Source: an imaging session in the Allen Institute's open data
# One neuron grows its bursts while a few others switch between two modes

For eleven minutes, a mouse earned water with the activity of one neuron in its motor cortex. That neuron behaved much as the experimenter intended, and its bursts grew as the task was made harder. The surprise lay elsewhere in the same patch. Two cells with no control over the reward were nearly silent for two minutes, then switched on within a single trial and fired after almost every drink. About two minutes later that response vanished, and later still it came back. A third cell kept the opposite schedule, and the mouse's licking changed with each switch.

At rest, just before the task, these three cells had tended to fire together with the rewarded neuron. During the task that group came apart. This small patch of cortex therefore showed two kinds of change at once: a gradual one in the cell that mattered for reward, and a reversible one around it.

## The circuit and the task

Layer 2/3 of primary motor cortex is a network of excitatory and inhibitory neurons. The excitatory cells receive sensory and other long-range input, excite one another, and drive the deeper layers that send commands out of the cortex. A brain-computer interface makes reward depend on one chosen cell, the conditioned neuron, and so asks how selectively this network can change. In a published study of this task, mice raised the conditioned neuron's activity within tens of trials, while most surrounding cells changed little (Daie and colleagues, 2026, bioRxiv preprint).

Here, 24 hand-picked cells were imaged 150 micrometres deep, in a field about 0.6 millimetres across. The mouse was a head-fixed female aged five and a half months, whose excitatory neurons made the calcium indicator jGCaMP8s. It was the first session in this field of view, though not necessarily the animal's first experience of the task. Activity is given as ΔF/F, the rise in fluorescence over a cell's baseline, so that 1.0 means a doubling. It is a slow, indirect measure of firing.

About three minutes of rest were followed by 77 trials. At each trial's start a water spout withdrew and a tone sounded. Whenever the conditioned neuron was brighter than a threshold, the spout stepped towards the mouth, faster for greater brightness. The mouse had ten seconds to bring it within reach and could then lick for water. After a reward, the next trial waited until the neuron had gone quiet. The experimenter made the task harder four times, at trials 10, 19, 35 and 51, until full spout speed needed eleven times as much brightness above threshold as at the start. The mouse collected 69 rewards, including all of the first 59.

## A few cells switch on and off for minutes at a time

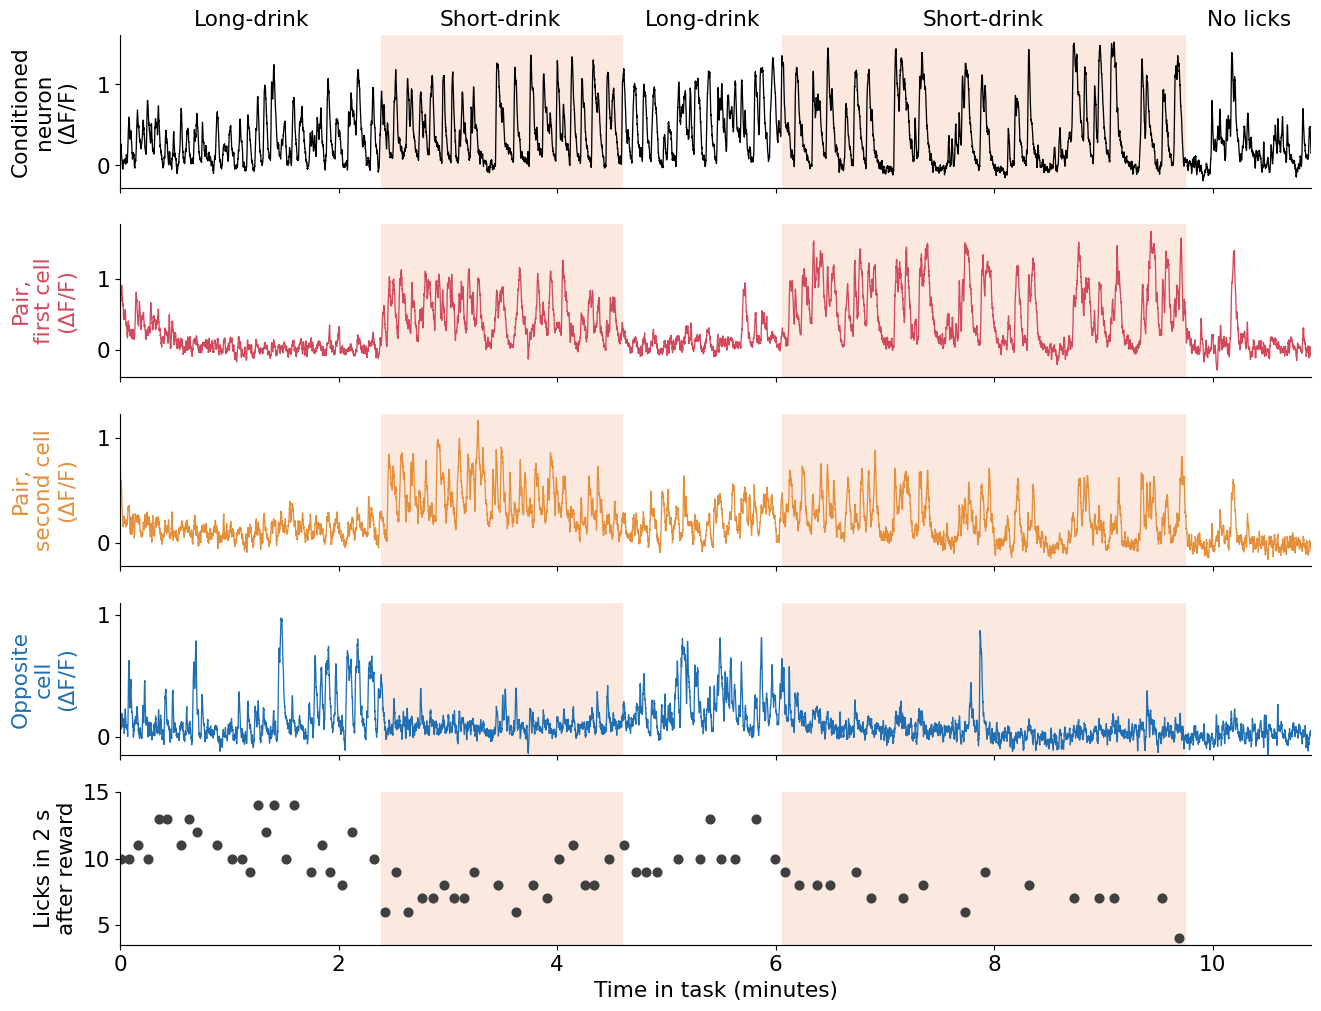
The two clearest switching cells, here called the pair, divided the session into four stretches of 1.5 to 3.7 minutes, with boundaries at trials 25, 43 and 54. In the window from 1.5 to 3.5 seconds after reward, the first cell of the pair averaged 0.09, 0.77, 0.06 and 1.04 across these stretches. The second cell followed with 0.12, 0.59, 0.16 and 0.46. The opposite cell did the reverse, with 0.17, 0.09, 0.27 and 0.08. At least two more cells followed the pair's schedule less cleanly, one of them with 0.33, 0.52, 0.10 and 0.42.

The first switch was abrupt. The first cell of the pair gave no response after the reward on trial 24 and reached 0.79 on trial 25. Over the session, its responses crossed between low and high only 9 times, against about 34 times if the trials had come in random order. The division was not perfect. The cell was moderately active in the first six trials, and it dipped on two trials within its active stretches.

Licking changed in step, although it played no part in drawing the boundaries. In the two seconds after reward, the mouse made on average 11.1, 7.9, 10.4 and 7.4 licks in the four stretches, in bouts lasting about 1.5 or 1.2 seconds. These are therefore called the long-drink and short-drink modes, with the pair active in the short-drink mode. The link survived removal of the overall downward trend, and it was stronger than for any other alignment of the two series in time (p ≈ 0.014). Fading thirst alone does not explain it, because vigorous licking returned in the third stretch.

Movement of the brain is an unlikely cause. The focal plane did sit about 1.5 micrometres off during the first short-drink stretch, but it was back near its early position during the second, when the pair was just as clearly active. The effects in the pair and the opposite cell remained after allowing for measured displacement and for background fluorescence. Nor did any switch coincide with a change in difficulty; each came three to eight trials after one.

The likeliest explanation, and it is a guess, is that the mouse had two ways of finishing a drink. In one, it may have cut licking short to adjust its paws or posture, with the pair taking part in that movement. Mice in other tasks alternate between minutes-long performance states that can be predicted from their pupil size and uninstructed movements (Hulsey and colleagues, 2024, Cell Reports). With only three switches and no measure of the limbs, this session cannot separate a change of movement from a change of arousal. It does show that a cell which seems to have been recruited by learning can drop out again two minutes later.

## The task splits a group that fires together at rest

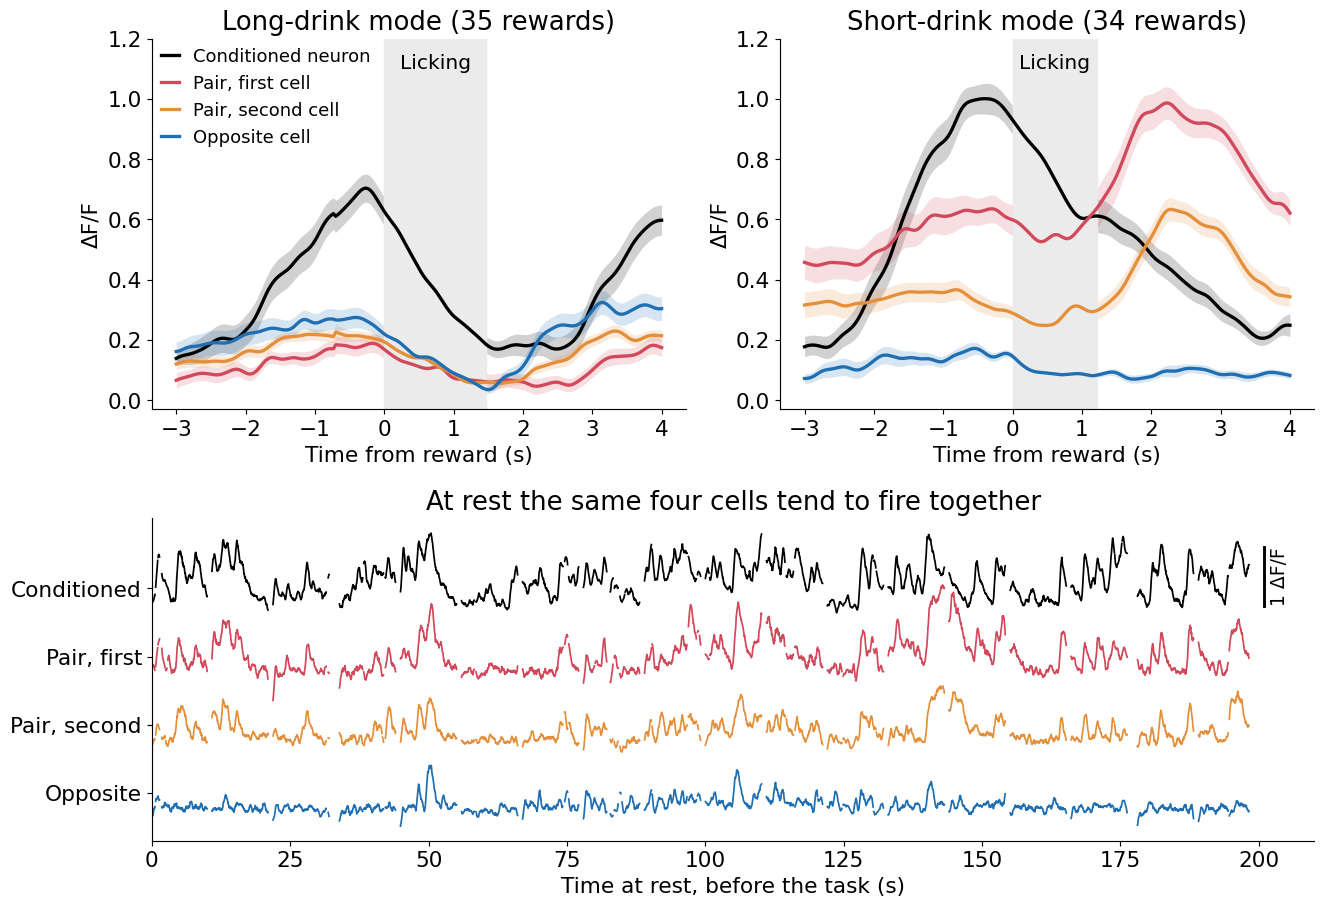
At rest, the conditioned neuron and the pair were the most tightly linked cells in the sample. The two cells of the pair correlated at 0.80, and the conditioned neuron correlated with them at 0.64 and 0.65. The median for all cell pairs was 0.11. Even the opposite cell belonged to this group, correlating at 0.46 with each of the other three. These links appeared in both halves of the rest period and were only slightly weakened by removing the shared background. The cells' frame-to-frame noise was independent, so they were not one cell measured twice.

During the task, the conditioned neuron's correlations with the pair fell to 0.36 and 0.29. In the first short-drink stretch, when all three cells were strongly active, they were close to zero (0.10 and −0.07). The cells had taken different places in the trial. The conditioned neuron peaked about 0.3 seconds before reward, while the pair surged as licking ended and peaked a little over two seconds after reward. The opposite cell separated from the pair by being active in different minutes, and its correlations with them fell to −0.10 and 0.12.

In the last short-drink stretch, the first cell of the pair also fired during the spout's approach, and the conditioned neuron's correlations with the pair rose to 0.56 and 0.47. Much of that rise, however, came from long silences that all three cells now shared. In the seconds around the conditioned neuron's large bursts, the correlations were still only 0.23 and 0.09, against 0.61 and 0.65 around such bursts at rest. The cells were active in the same episodes but still peaked at different moments.

Such quick changes are more simply explained by changing input than by rewiring. These cells may share a source of drive that dominates at rest, and receive separate inputs that dominate during the task. Activity tied to the end of drinking has been reported in this task (Daie and colleagues), and the pair may be an example. However, the moment of their rise did not reliably follow the length of individual lick bouts, so a fixed delay after reward remains possible.

## The conditioned neuron's bursts roughly double

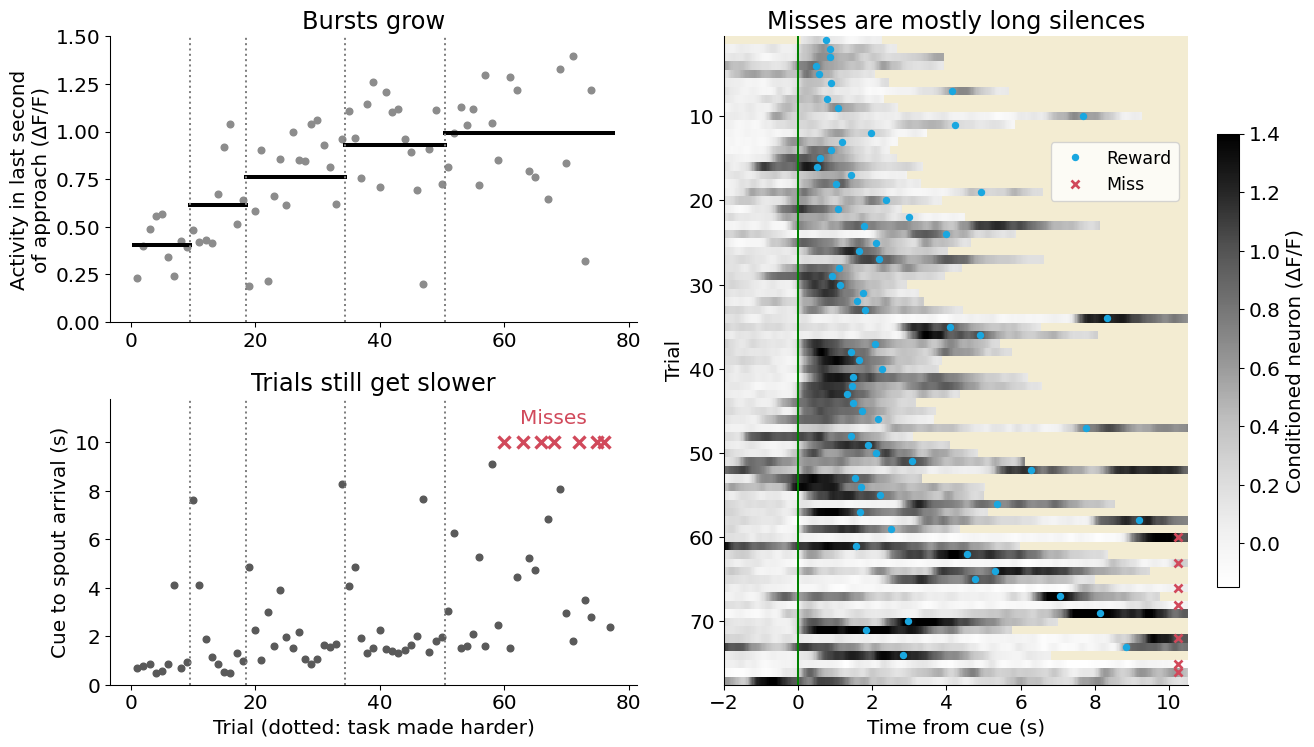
The black bars mark the average at each level of difficulty. In the right-hand panel each row is a trial, with beige filling the space after it has ended.

In the last second of the spout's approach, the conditioned neuron averaged 0.40, 0.62, 0.76, 0.93 and 0.99 across the five levels. Its gain of 0.59 was the largest of the 24 cells, against a median of 0.02 for the others. The runner-up was the first cell of the pair, at 0.40, partly because the session started in one mode and ended in the other. Between an early and a later run of long-drink trials, the conditioned neuron gained 0.32 and no other cell gained more than 0.15. Its growth then levelled off. From the first short-drink stretch to the second it gained only 0.02, while the first cell of the pair and one other cell each gained nearly 0.3. Being correlated with the conditioned neuron at rest did not reliably predict a cell's gain (rank correlation 0.17).

A harder task could inflate these numbers by itself, because the spout then tends to arrive only during large bursts. But growth also appeared in the first half second after the tone, before any reward and counting every trial. There the neuron rose from 0.46 at the first level to 0.76 at the fourth, before slipping to about 0.6 at the fifth, when it often started late. The cell's baseline did not brighten over the session, and most of the upward trend in its bursts remained after allowing for background and brain displacement.

The growth was largely selective, as in the published work, and it was useful. Replayed against the final difficulty, the activity of the first nine trials, with its frequent pauses for drinking, would have brought the spout in on time in only about a third of them. The real figure at that level was 20 of 27. Reward may have strengthened inputs to this cell, or the mouse may have made an action that already drove the cell more forcefully. The recording fits both.

## Much of that growth is a return to the resting level

The rest period puts this gain in a different light. With no reward on offer, the conditioned neuron was already busy, producing 44 bursts in 3.3 minutes and averaging 0.45, or 0.33 under a cautious allowance for a brighter baseline at rest. Over the whole of the first level of the task, it averaged only 0.25. It climbed to 0.48 by the fourth level and fell to 0.40 in the fifth. So the cell began the task below its resting activity and needed some 20 to 35 trials to get back.

Indeed, its resting activity would have met the hardest criterion in about 80% of ten-second windows, or about 60% under the same allowance. That is comparable to the 74% achieved in the task. The final success rate alone is thus no proof of a new skill.

What the task added was timing and, later, height. In its most regular run, trials 37 to 43, the burst was half developed about 0.1 seconds after the tone, give or take 0.2 seconds. The spout began to withdraw just before the tone and may have been the real trigger. Counting all bursts, rewarded or not, the typical peak was 0.67 at the first level and 1.14 at the last, compared with 0.93 at rest. On 10 of the last 19 rewarded trials, the peak topped anything seen at rest.

A plausible reading is that frequent easy rewards kept interrupting the cell early on, since its activity falls during drinking. As the demand rose, the circuit packed about the same total activity as at rest into taller bursts, placed where they moved the spout.

## The previous trial leaves only a weak trace

The size of one burst said little about the size of the next once the session-long rise and plateau were removed (rank correlation 0.05). Longer pauses after the previous reward were followed by somewhat larger bursts (0.34, over 63 trials). This might reflect recovery from adaptation, but it is tentative. It was one of several comparisons, and it was not reliable in the first second after the tone.

The neuron often started before it was asked to. It was already above threshold just before the tone on 20 of 34 long-drink trials and on 10 of 42 short-drink trials. That difference is only suggestive, given so few switches (p ≈ 0.09). Because the tone came a predictable two seconds after the cell went quiet following a reward, early firing could be either anticipation or a rebound after drinking. It gave at most a small head start (rank correlation about −0.2 with the time the spout took to arrive).

## Late failures are failures to start

All seven misses came in the last 18 trials. One might expect them to reflect bursts that were too small for the hardest setting. Instead, on six of the seven, the neuron sat at baseline, averaging between −0.07 and 0.01 over the first seven seconds. On two of those it then produced a full-sized burst, peaking near 1.4, too late to finish the approach. Only one miss involved sustained but insufficient activity.

When the late trials succeeded, which itself favours large bursts, the bursts were as large as ever: 0.98 from trial 60 onwards, against 0.95 in trials 35 to 59. What declined was their promptness. The neuron was clearly active in about the first second after the tone on 20 of 25 trials in the earlier period, but on only 8 of the next 17.

By then, water had become costly. From the first level to the last, the median completed approach had lengthened from 0.8 to 3.1 seconds. The wait from reward to the next tone had grown from 3.5 to 5.7 seconds, as the neuron took longer to go quiet. Income fell from about 12 rewards a minute to 4. On the final trial the spout arrived, and no lick was recorded in the following half minute.

This pattern points to waning motivation, from satiety or the poorer return, more than to an exhausted cell. The burst remained available, but the start of a trial no longer reliably released it. In the last minute, two other cells that had been subdued in the preceding minutes rose from 0.05 and 0.09 to 0.19 and 0.29, near their resting level of 0.24. That hints that the circuit was drifting back to its resting state.

## Drinking dims most of the patch

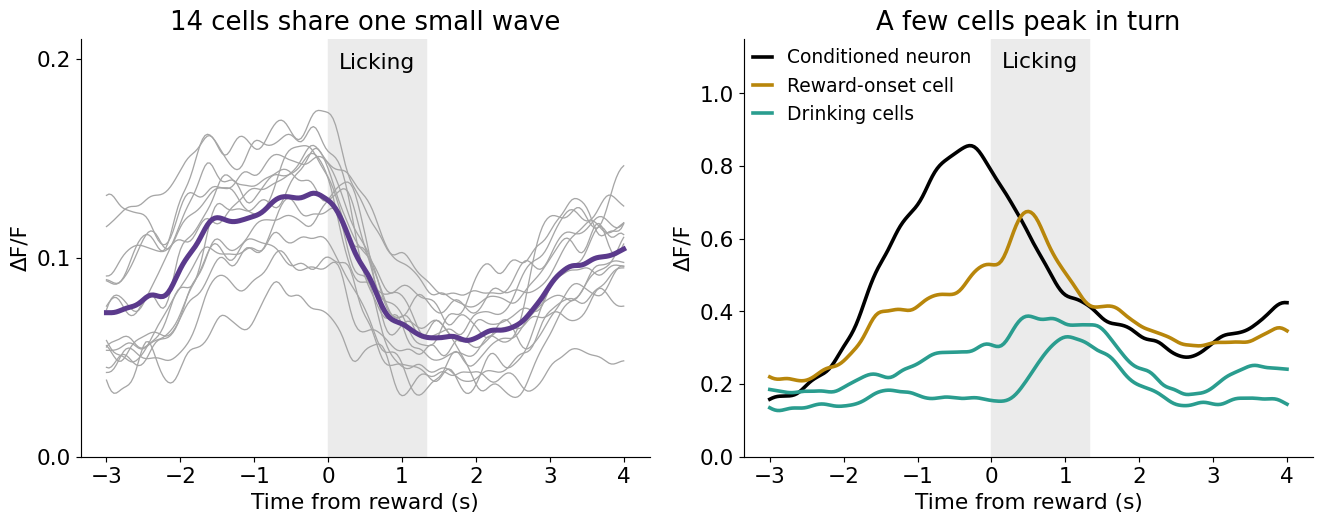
Licking, at about seven licks a second, was not what drove most of these cells. Seventeen of the 24 were reliably dimmer about a second into the drink than during the approach. Only two were reliably brighter, and these drinking cells peaked about 0.5 and 1.0 seconds after reward. Another, the reward-onset cell, rose during the approach and peaked sharply half a second after reward. Together with the conditioned neuron and the pair, they formed a sequence spanning approach, first contact, drinking and its aftermath.

Fourteen cells had little trial-locked pattern of their own. They all showed nearly the same small wave (its average is drawn in purple), about 0.1 in size, which rose during the approach and fell during the drink. Each counts as task-modulated against shuffled timing, but much of that signal probably comes from neuropil, the mesh of axons and dendrites around the cell bodies. With the wave subtracted, only the conditioned neuron, the opposite cell and one other still dimmed by more than 0.03. The firing of most of the fourteen may thus be largely indifferent to the task. Some were plainly capable of more: one gave a few large bursts within about 40 seconds in mid-session and hardly any during the rest of the task.

The shared wave suggests that the local tissue is most active while the mouse works to bring the spout in, and relaxes when water arrives. That would fit a region more concerned with limb or body movement than with the tongue. The mouse sat in a tube, and neither running, limb movement nor pupil size was available, so this remains an inference.

## What this session adds

This is one mouse and 24 selected cells, so the fractions are not a census of layer 2/3. Within those limits, the session shows largely selective growth in a rewarded neuron, starting from below its own resting level. Its closest resting partners did not simply grow with it. They peaked at another moment in the trial, and came and went with the way the mouse drank. A comparison of only the first and last trials would have shown a second cell growing, and missed that it had switched on, off and on again along the way.

